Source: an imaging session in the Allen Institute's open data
# Inhibitory neurons in visual cortex keep track of where the light and dark stripes lie

Turn a pattern of horizontal black and white stripes upside down and it is still a pattern of horizontal stripes. Its orientation, contrast and average brightness are unchanged. Inhibitory neurons in the mouse's primary visual cortex (V1) are often described as pooling the activity around them, and a cell that pooled everything should hardly notice.

In this mouse they noticed. More than half of 439 inhibitory cells told the two versions apart. The population separated them more widely than it separated horizontal from vertical stripes, although two versions of the vertical stripes were much less distinct. Some cells rose while their neighbours fell, and they stayed apart for as long as the motionless pattern remained on the screen. Running doubled the gap. Beneath a large common signal about the animal's own movement, the inhibitory network carried a steady, cell-specific record of a still image.

## The circuit and the experiment

Other work divides cortical inhibition among several families. Parvalbumin (PV) cells inhibit the bodies of excitatory neurons, and somatostatin (SST) cells inhibit their dendrites. Vasoactive intestinal peptide (VIP) cells mainly inhibit other inhibitory cells, especially SST cells. Layer 1, at the surface, has further types. In this four-month-old female, the calcium indicator jGCaMP8s was targeted to all of them, so no recorded cell's family is known.

Eight planes of V1, each 400 µm square and from 32 to 322 µm deep, were imaged about 11 times a second. Of 526 apparent cell bodies, 87 were set aside as probable duplicates, mostly images leaking between planes. Activity is given as ΔF/F, the percentage by which a cell's fluorescence exceeds its baseline, and differences are in percentage points. The mesh of labelled axons and dendrites between the cell bodies is called the neuropil.

The session belongs to the first stage of training on a change-detection task (Groblewski et al., 2020). The head-fixed mouse was free to run on a disc. For 15 minutes it faced a stationary striped pattern, or grating, which turned by a right angle every 6 to 12 seconds. Each of the 118 changes was followed 0.12 s later by water, whatever the mouse did.

There were four gratings: 0° and 180°, taken here to be vertical, and 90° and 270°, taken to be horizontal. The published protocol centres a black–white edge on the screen in the next stage of training. If the same held here, a half turn exchanged the black and white bars. That is an inference, because the images were not kept with the recording.

## Two versions of the same stripes drive different cells

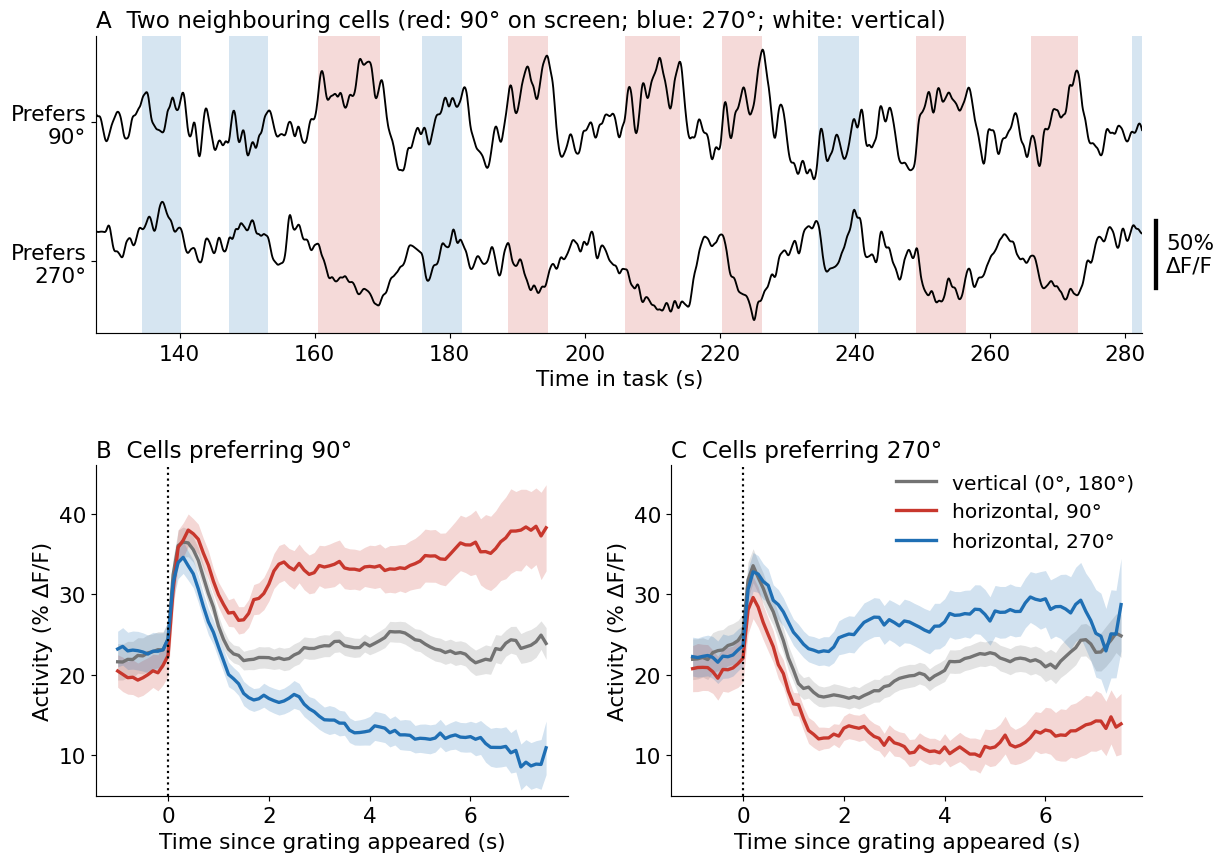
*A: two cells 41 µm apart, chosen as clear examples. B, C: group averages with standard errors, on trials not used to assign the cells.*

Between 2 and about 6 s after a change, 242 cells (55%) held different levels of activity for the two horizontal gratings. This count allows for running, licking and slow drift. Shuffling the trials typically gave no such cells, and more than 25 in under 1% of shuffles. Of the 242, 135 preferred 90° and 107 preferred 270°. The two groups are the ends of a continuous range of preference.

The first group sat at 34% ΔF/F for its preferred grating and 14% for the opposite one. The second sat at 27% and 12%. For both, the vertical gratings gave intermediate averages, about 24% and 21%. For about half of these cells, the worst of the four gratings had the same orientation as the best. Because the groups moved in opposite directions, the mean of all cells differed by only 3 points between the two gratings.

Orientation mattered too: 44% of cells distinguished horizontal from vertical. But the two horizontal gratings produced the most dissimilar population patterns of any pair. They lay 0.53 apart, in units of a cell's ordinary fluctuation, against 0.36 to 0.44 for gratings at right angles. The cells' activity identified which horizontal grating was showing on all 59 trials, each tested without being used for training. Running and licking identified it on 49%, which is chance. With all the surrounding neuropil signal subtracted, 246 cells were selective.

The likely mechanism is unequal input from the pathways that signal light and dark, the ON and OFF pathways. A cell whose patch of visual space lies under a white bar in one grating lies under a black bar in the other. Mouse V1 is known to contain ON and OFF domains (Tring et al., 2022). PV cells, though broadly tuned, connect most strongly with excitatory cells that respond as they do (Znamenskiy et al., 2024). Such wiring could pass a light or dark bias on to an inhibitory cell. Four gratings cannot show whether the cells respond to local brightness or to which side of an edge is bright.

## The signal lasts, but is weaker for vertical stripes

Responses to an unchanging image usually fade. This difference persisted. The gap between preferred and opposite gratings was 7 points in the second half of the first second and 18 points at 3–4 s. On the 21 horizontal trials that lasted long enough, it was 20 points at 7–8 s. It halved within 0.9 s once the grating was replaced, so it depended on the stimulus being present.

The slow climb need not mean that firing built up. Calcium accumulates, and spike rates roughly estimated from the fluorescence showed the full difference within the first third of a second. In those estimates it then halved, recovering fully if the mouse ran but settling at about a third of its first size if the mouse stood still. The drive seems to start promptly and persist, perhaps fading partly at rest. Sustained input from the thalamus could supply it, as could small eye movements that keep refreshing the image.

The vertical pair behaved differently. Only 88 cells (20%) distinguished 0° from 180°, and the population patterns were just 0.24 apart. The cells identified the grating on 83% of trials. A cell's preference within one pair said almost nothing about its preference within the other (correlation 0.06).

One guess is that the eyes blur the vertical pair. Head-fixed mice make mostly horizontal eye movements (Zahler et al., 2021), which would carry vertical bars across a cell's field while leaving horizontal bars in place. In the neuropil, the vertical difference was only about a third of the horizontal one. It still identified the grating on 98% of trials, so the bars' position was far from scrambled. They may simply have fallen less favourably on this patch of cortex. No eye record was available to decide.

## The neuropil forms a map that single cells barely follow

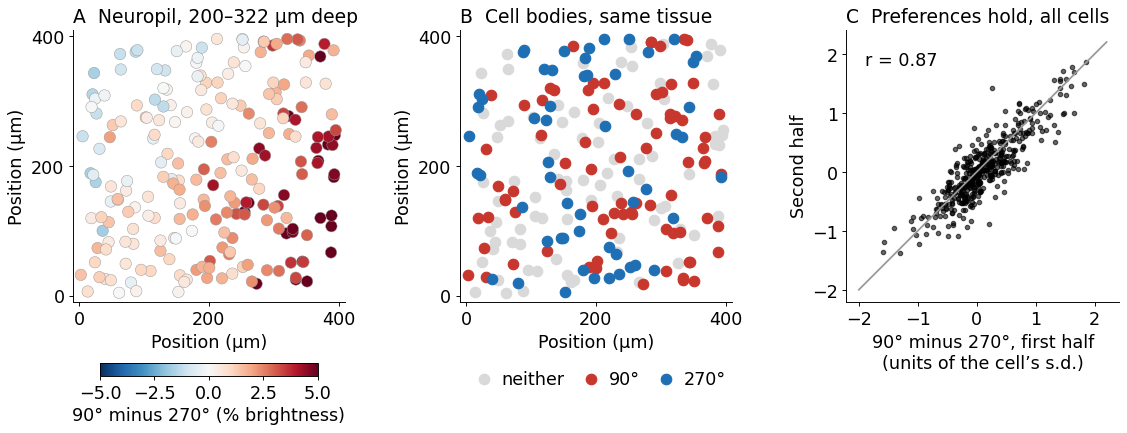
*A: preference of the neuropil around each deeper cell. B: preference of the cells themselves. C: each cell's preference in the two halves of the session.*

The inhibitory neuropil changed its preference smoothly across the field. It strongly favoured 90° on one side and was neutral, or slightly favoured 270°, in the opposite corner. The slope pointed the same way in all eight planes, to within about 35°. In the four deeper planes, position explained 59% of the variation in neuropil preference.

Among the cell bodies in that same tissue, position explained 4%. This slope was in the same direction and exceeded chance, but opposite preferences were thoroughly mixed. Selective cells less than 50 µm apart in a plane shared a preference 52% of the time, compared with 50% for cells more than 300 µm apart. Across all planes, in the quarter of the field where the neuropil most favoured 90°, 42 cells agreed with it and 20 preferred 270°. Seventeen of those 20 leaned that way even before any neuropil was subtracted.

These scattered preferences were stable, correlating at 0.87 between the halves of the session. Of 151 cells that were clearly selective in the first half, 147 leaned the same way later.

The slope probably reflects V1's map of visual space, with different parts of the field looking at different parts of a stripe. The neuropil averages many cells and reveals that bias, while each cell's own inputs presumably outweigh it. An inhibitory cell here was not a copy of the local inhibitory average.

Shared fluctuations also depended little on distance. With the effects of the gratings, running and licking removed, cells within 50 µm correlated at 0.14 and cells over 300 µm apart at 0.12. Depth mattered somewhat more: the correlation fell from 0.13 within a plane to 0.08 across 200 µm or more. A widely broadcast input, such as arousal, would produce this pattern.

## Running lifts most cells and doubles the held signal

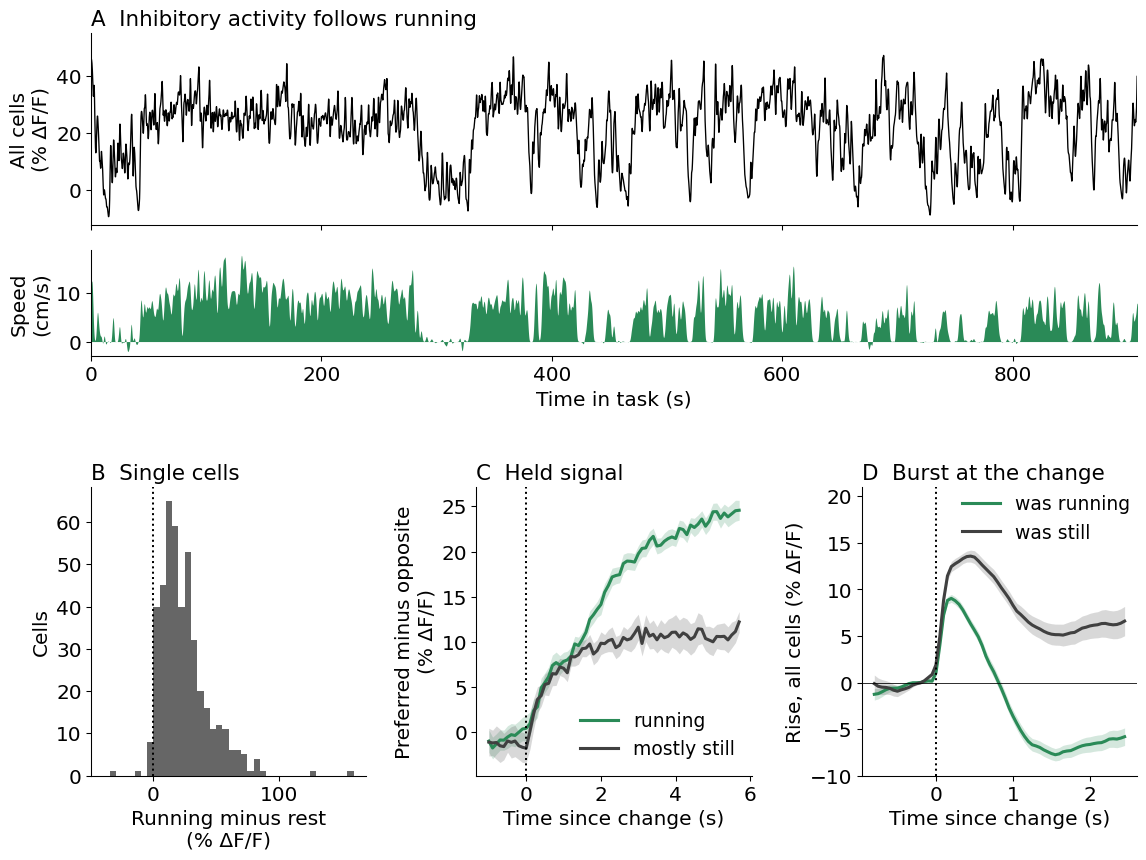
*A: mean activity and speed. B: the effect of running on each cell. C: the gap between the horizontal gratings in selective cells. D: the response to a change, relative to the preceding level.*

The mouse ran faster than 3 cm/s for 63% of the task, and running was the largest measured influence on these cells. Mean activity was 4% ΔF/F during sustained rest and 28% during running. Running alone predicted 60% of the variance of the population mean, and 16% of that of the median cell.

In all, 84% of cells rose with running beyond chance, and only six cells fell. The median cell gained 20 points, and the middle 80% of cells gained between 4 and 52. With the entire neuropil signal subtracted, 69% still rose and 7% fell. Movement of the brain would be unlikely to brighten most cells in all eight planes.

The effect saturated quickly. Activity was 22% at 2–4 cm/s, 28% at 6–8 cm/s and 30% above 12 cm/s. The cells reported that the animal was moving much better than how fast.

Running also enlarged the visual signal. The gap between the horizontal gratings was 21 points on 35 running trials and 11 points on 15 mostly still trials. The ratio was 2.0, with a 95% interval of 1.6 to 2.6, and it was similar in both halves of the session. The running and resting curves overlapped for the first second or so, when a running mouse had paused to drink, and parted as it set off again.

This agrees with the finding that locomotion activates VIP, SST and PV cells together during visual stimulation (Pakan et al., 2016). The probable cause is a mixture of neuromodulators, such as acetylcholine, and stronger excitatory drive. Running cannot be separated from arousal here. An indicator that responds more steeply at higher calcium could also contribute to the doubling.

## Each change evokes a common burst that running does not enlarge

At each change the population produced a brief burst. It began at about 40 ms, was half grown by about 60 ms and peaked near 0.2 s. It was therefore under way before the water arrived, though water could add to its later part. It involved 80% of cells, or 61% with all neuropil subtracted. A plausible source is the volley of excitation that follows when half the screen suddenly changes brightness.

Over its first 0.4 s the burst averaged between 8.6 and 9.3 points for each of the four gratings. Yet it already carried the selective signal. Only 42 cells distinguished the horizontal pair in so short a time, and none the vertical pair, but the pattern across all cells identified the horizontal grating on every trial.

Unlike the held signal, the burst did not grow with running. In the first 0.2 s, before the mouse slowed, it was about 8 points during running and 9 from rest, with no reliable difference. The two parted mainly as the running mouse began to brake, giving 7.6 against 11.3 points over 0.4 s. Running therefore did not multiply all visual responses by one factor.

A dip followed the burst, and it could be mistaken for suppression by reward. It tracked the animal's braking. A running mouse slowed from 9.6 to 2.5 cm/s to drink, and activity then fell 6 points below its earlier level. When the mouse had been still, the same change and the same water left activity 6 points higher. Licking without a change produced no burst in the population mean, which fell by 1 point across 107 such bouts.

Neither the burst nor the speed of the mouse's response showed clear learning. The burst averaged 9.2 points in the first half and 8.5 in the second. The first lick came a median of 0.58, 0.60 and 0.53 s after the change in successive thirds of the session. Licking between rewards did decline, from 1.3 to 0.8 licks per second, which could reflect either early learning or waning thirst.

## Deeper cells give more weight to vision

The balance between seeing and running shifted with depth. In the 220 cells between 32 and 164 µm, the burst was 22% as large as the effect of running. In the 219 cells between 200 and 322 µm it was 49% as large. From the upper group to the lower, the share of cells distinguishing the horizontal pair rose from 49% to 62%. For the vertical pair it rose from 10% to 31%.

Optics may contribute: the two groups were imaged by separate beams, much of the shift was a step at that boundary, and three of the upper planes were dim. However, the bright uppermost plane behaved like the other upper planes, and the shift persisted among the cells that stood out best from the background (16% against 38%). The deepest plane was an exception, since its 11 such cells resembled superficial ones. Even at 32 µm, nominally layer 1, 25 of 56 cells distinguished the horizontal gratings.

Known anatomy offers an explanation. VIP and layer 1 cells, which receive strong modulatory and long-range input, are concentrated near the surface. PV and SST cells become more common towards layer 4, where most input from the visual thalamus arrives. The shift may reflect this changing mixture of cell types.

## Removing the stripes uncovers two opposed minorities

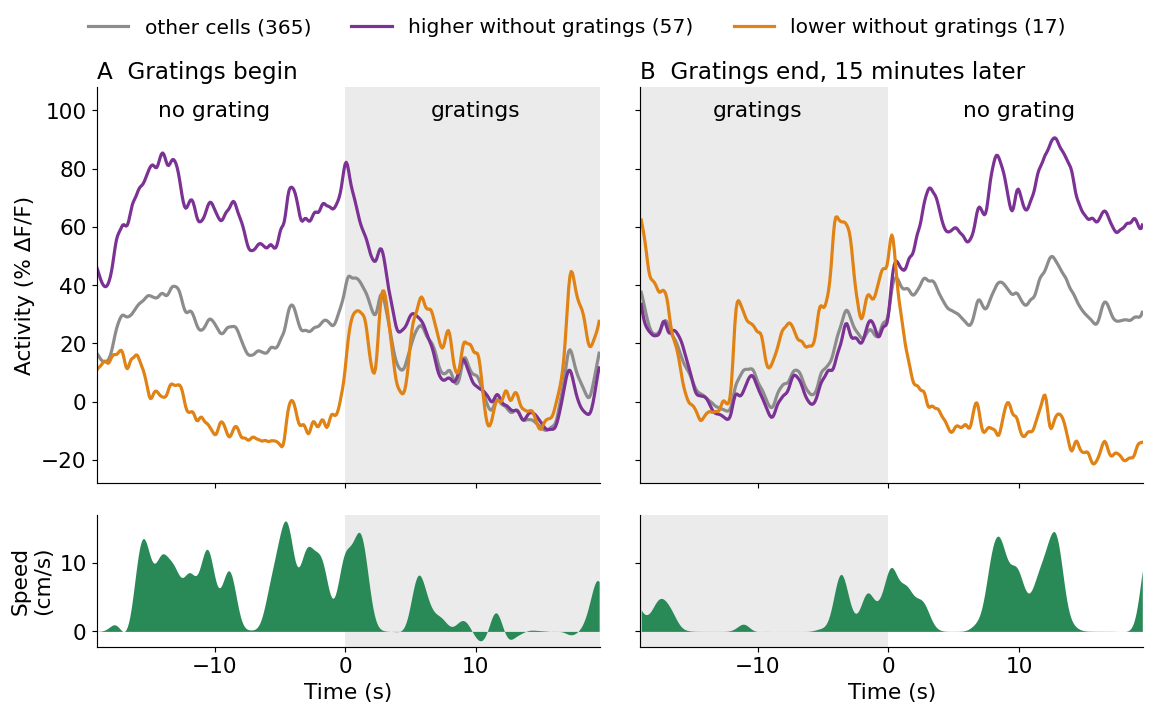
*Cells that were unusually active or unusually quiet in both periods without a grating, shown in the periods used to choose them. Negative values lie below the cells' usual baseline.*

The recording included about 20 s before the first grating and 20 s after the last, when the screen was presumably blank and no water came. In both periods, 57 cells (13%) were more active than their behaviour during the task predicted. They reached 67–68% ΔF/F, against 27% while the mouse ran in front of gratings. Seventeen cells (4%) did the reverse, falling from 34% to between −5% and −9%. The groups are the tails of a continuous range. During the task both rose with running, and their averages often moved together.

Two short periods are thin evidence. The final one raised almost half of all cells, so about 39 would have qualified as high in both by coincidence, whereas only about 3 would have qualified as low. Still, the 83 cells picked as high from the opening period alone were twice as active in the closing period as during running with gratings (57% against 29%).

Cells that preferred the blank screen made up 21% of those at 120–200 µm, but 5% of those below 250 µm. Of the 17 cells that needed the gratings, 14 lay at 200 µm or deeper, and their burst was unusually large, 22 points against 8 in other cells.

In other work, high-contrast gratings suppress many VIP cells and drive SST cells, and the two types inhibit each other (Millman et al., 2020). It is a reasonable guess that the first group is rich in VIP cells and the second in SST cells. The match is imperfect, because 48 of the 57 still rose briefly at each change. If the stripes suppress them, they do so through their continued presence.

## What this session adds

These are 15 minutes from one patch of cortex in one mouse, with no excitatory cells recorded. Within those limits, the same inhibitory cells carried three signals: a high common level while the animal moved, a brief shared burst when the scene changed, and a lasting pattern specific to the stripes on the screen. The third nearly cancels in the population average, and much of it would be missed if gratings of the same orientation were treated as one stimulus. It was present from the first half of a session at the earliest stage of training, so it probably belongs to the circuit's existing visual wiring. If these cells contact different targets, a still image could set which excitatory neurons are inhibited for seconds at a time.

